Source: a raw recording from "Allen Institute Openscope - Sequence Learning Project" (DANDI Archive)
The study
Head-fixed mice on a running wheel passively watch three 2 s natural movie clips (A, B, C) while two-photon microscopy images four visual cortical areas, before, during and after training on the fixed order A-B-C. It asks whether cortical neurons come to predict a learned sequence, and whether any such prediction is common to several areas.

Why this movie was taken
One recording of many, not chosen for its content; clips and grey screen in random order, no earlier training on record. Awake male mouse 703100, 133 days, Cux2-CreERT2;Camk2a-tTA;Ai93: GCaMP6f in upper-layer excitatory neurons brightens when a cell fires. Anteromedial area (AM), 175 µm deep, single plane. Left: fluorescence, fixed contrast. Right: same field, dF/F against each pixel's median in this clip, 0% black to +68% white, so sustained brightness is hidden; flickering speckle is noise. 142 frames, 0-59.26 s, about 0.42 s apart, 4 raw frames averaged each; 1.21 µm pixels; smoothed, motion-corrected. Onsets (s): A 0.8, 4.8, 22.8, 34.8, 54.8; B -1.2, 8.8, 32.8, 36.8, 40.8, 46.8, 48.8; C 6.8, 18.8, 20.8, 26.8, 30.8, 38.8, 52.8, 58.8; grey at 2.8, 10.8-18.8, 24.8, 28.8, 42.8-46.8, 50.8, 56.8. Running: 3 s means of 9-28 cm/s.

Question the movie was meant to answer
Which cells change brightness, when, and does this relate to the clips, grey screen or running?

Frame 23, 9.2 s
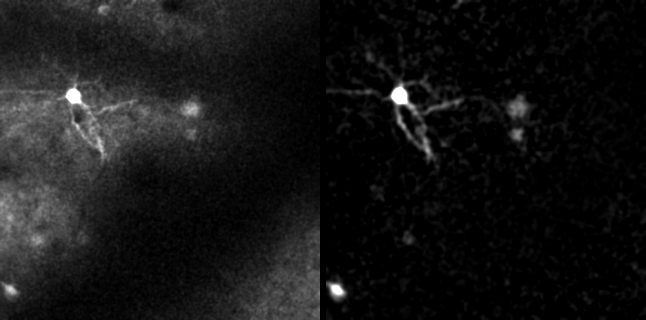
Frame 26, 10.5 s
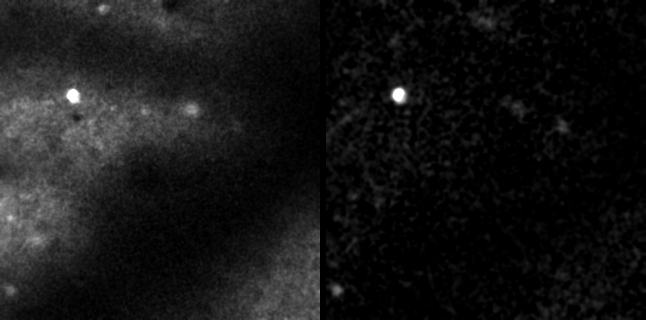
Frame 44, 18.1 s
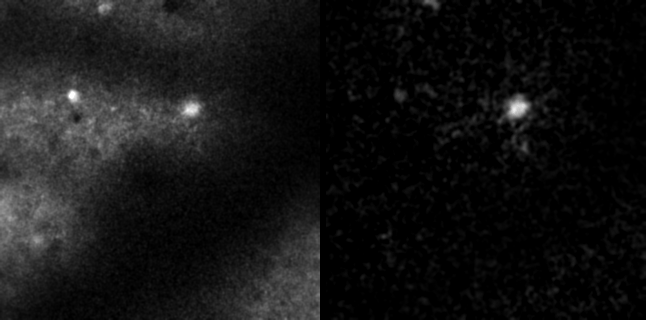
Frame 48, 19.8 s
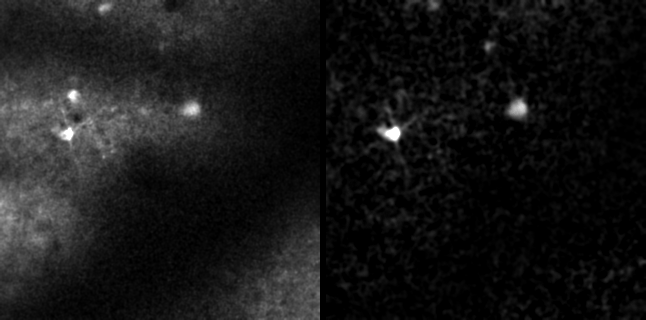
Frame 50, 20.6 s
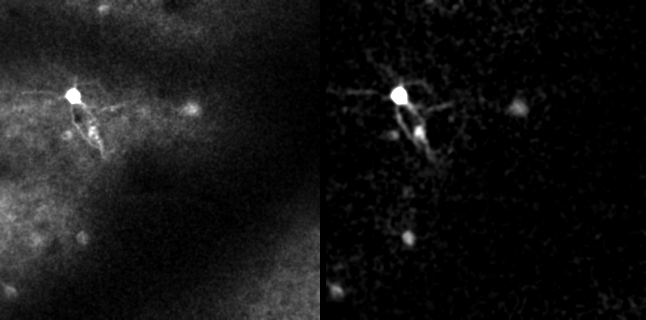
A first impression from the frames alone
Some presentations of C recruit largely the same scattered set of neurons together, while other C's recruit few of them. Seen: at 8.4 s (1.6 s into C) and 40.3 s (1.5 s into another C), the neuron below the band, the cell left of and above it, and the cell beneath the far-end cell are lit in matching places. The earlier notes did not link the left cell across the two C's. The neighbour below the brightest cell joined both times (faint at 8.0 s, strong at 39.9 s). At 20.2-20.6 s (1.4-1.8 s into the C at 18.8 s) the below-band cell, the neighbour and the lower-corner cell light again. The C's at 20.8, 26.8 and 30.8 s recruit few of these cells, so failures may be shared rather than independent. The three successful C's followed A, grey and B, so the preceding stimulus does not explain it simply. Inference: an assembly tuned to mid-to-late C may be gated as a unit by state, running or adaptation. Unreliable single cells would then be one variable ensemble. Caveats: the below-band cell also fires outside C, and the lower-corner cell was already faint at 38.7 s, before C.

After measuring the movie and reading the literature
Do some clip showings recruit cells together?
A few brain cells lit together on three of seven showings of the same two-second clip, but only one of the five cells named is convincingly tuned to that clip, and seven showings are too few to tell shared switching from picking the best-matching few of many unreliable cells.

The needed test, many C trials with cell traces and pupil, could not be run: this is 59 s of a session of about 40,000 raw frames, with seven complete C's. What follows is limited by that.

Upper-layer AM neurons do light together on some showings of clip C. On 3 of 7 C's (6.8, 18.8, 38.8 s) at least two of the five named cells fire; on three none does; on one (52.8 s) only the neighbour does. All five coincide once. The three C's are the most alike of all 3,654 triples of epochs, and the cells lit at 6.8 s match C 38.8 and C 18.8 better than any of the other 26 epochs. That part of the observation stands.

Membership and timing are loose. The corner cell starts before the 38.8 s C and joins the 6.8 s C only as B begins; left and beneath-far-end cells miss 18.8 s. Only the neighbour strongly prefers C (4 of 7 C's, 0 of 22 other epochs); left is marginal (p 0.034), three cells show no preference. The 'failed' 20.8 s C had 6 of 23 other cells active.

Is the sharing more than chance? The cells were picked for coinciding, among 28. With that selection repeated on trial-shuffled data, p is 0.09-0.18 at the standard setting, and 0.017-0.65 over nine settings, 3 of them at or below 0.05. But this test finds a planted group of realistic participation only 45-64% of the time. Tests that select no cells lean positive (noise correlation p 0.017; first component p 0.027), and vanish when the five are removed (p 0.59). Grey shows shared fluctuation too (first component p 0.017). In other movies 0 of 3 testable C groups are significant, although 5 of 20 tests over all stimuli are, none for C. So weak grouping may exist in these data without being tied to C.

Cause is untested. Recency and running both separate the failed C's and are confounded. Pooled over 31 clip-selective cells, responses are 68 of 116 after short gaps and 49 of 80 after long ones; over 25 cells in running mice, correlation with speed is near zero.

Processing: averaging four frames (0.42 s) can make successive firing look simultaneous; smoothing, the per-clip median baseline and clipped dF/F change apparent size, so I used the raw panel. The 59 s excerpt can itself make a 3-of-7 pattern look like switching.

Nearest known is V1 work on sparse, trial-varying, nearly independent natural-image responses (PMC7018721), with gain-variable movie episodes and coactive ensembles. Nothing new is established. Verdict: co-lighting real, unit gating undecided, C tuning poor in 4 of 5 cells.

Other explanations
1. A C ensemble gated as a unit: 14%. For: 3 of 7 C's, template and triple results, p 0.017 and 0.027. Against: 4 of 5 cells weakly or not tuned to C; corner late or pre-onset; membership changes; 0 of 3 testable movies.
2. Running: 9%. For: five-set count against running over 7 C's rho 0.73, p 0.06; 0-of-5 C's at 9-13 cm/s, others 16-28. Against: non-C epochs rho 0.09; 25 clip-selective cells in running movies mean rho -0.00. Other cells' counts do rise with running over all epochs (rho 0.44, uncorrected p 0.016), so running is not excluded.
3. Adaptation to recent C: 9%. For: 3 of 3 C's at gaps of 2-6 s recruit none of the five; 4 of 4 at 8 s or more recruit at least one (rho 0.67, p 0.10; the gap before 6.8 s is only known to be at least 8 s). Against: 31 clip-selective cells, 68 of 116 responses at gaps of 6 s or less, 49 of 80 at 8 s or more; mean rho 0.02 (which replaces binned values of a check that mis-sorted 8 s gaps by rounding). Confounded with running here.
4. Imaging artefact: 3%. No shifts; separate somata; part of the signal near the brightest cell at 20.6 s is its dendrites.

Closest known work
Nearest: PMC7018721 (passages read), mouse V1, natural images: active cells differ across trials; pairs with similar filters are almost independent (median noise correlation 0.03). Same: sparse, variable responders. Differs: V1, static images, many trials.
PMC8397750 (passages read): V1 movie responses are precisely timed episodes of variable gain, with components shared between neurons. Differs: V1, weeks.
PMC4534383 (passages read): shared variability as population gain plus offset, including awake mouse V1; gratings.
PMC8376248 (passages read): layer 2/3 visual ensembles in spontaneous and evoked activity, tested by circular shifts. Same kind of coactive group.
PMC8967903 (passages read): running modulation mixed in sign across six areas including AM.
PMC4040453 (abstract opening only): response reliability and noise correlation in mouse visual cortex.
Left as new: nothing established; only clip-specific, recency- or running-gated recruitment in AM, untested.

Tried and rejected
My first draft called the gated group 'not supported' on the strength of 88-100% power; planting groups with realistic participation gave 45-64%, so I withdrew that. Circular-shift p 0.035 and pair-correlation p 0.002 are not used as proof because the cells were chosen for the coincidence. Rank 1 of 3,654 triples is not used as proof because C tuning alone can make C's alike. Adaptation and running as general rules: no consistent effect in pooled cells. Leave-one-out population correlation with running over C's (rho 0.93) rests on two preferring cells, not used. Motion or repeated frames: none in the main movie.

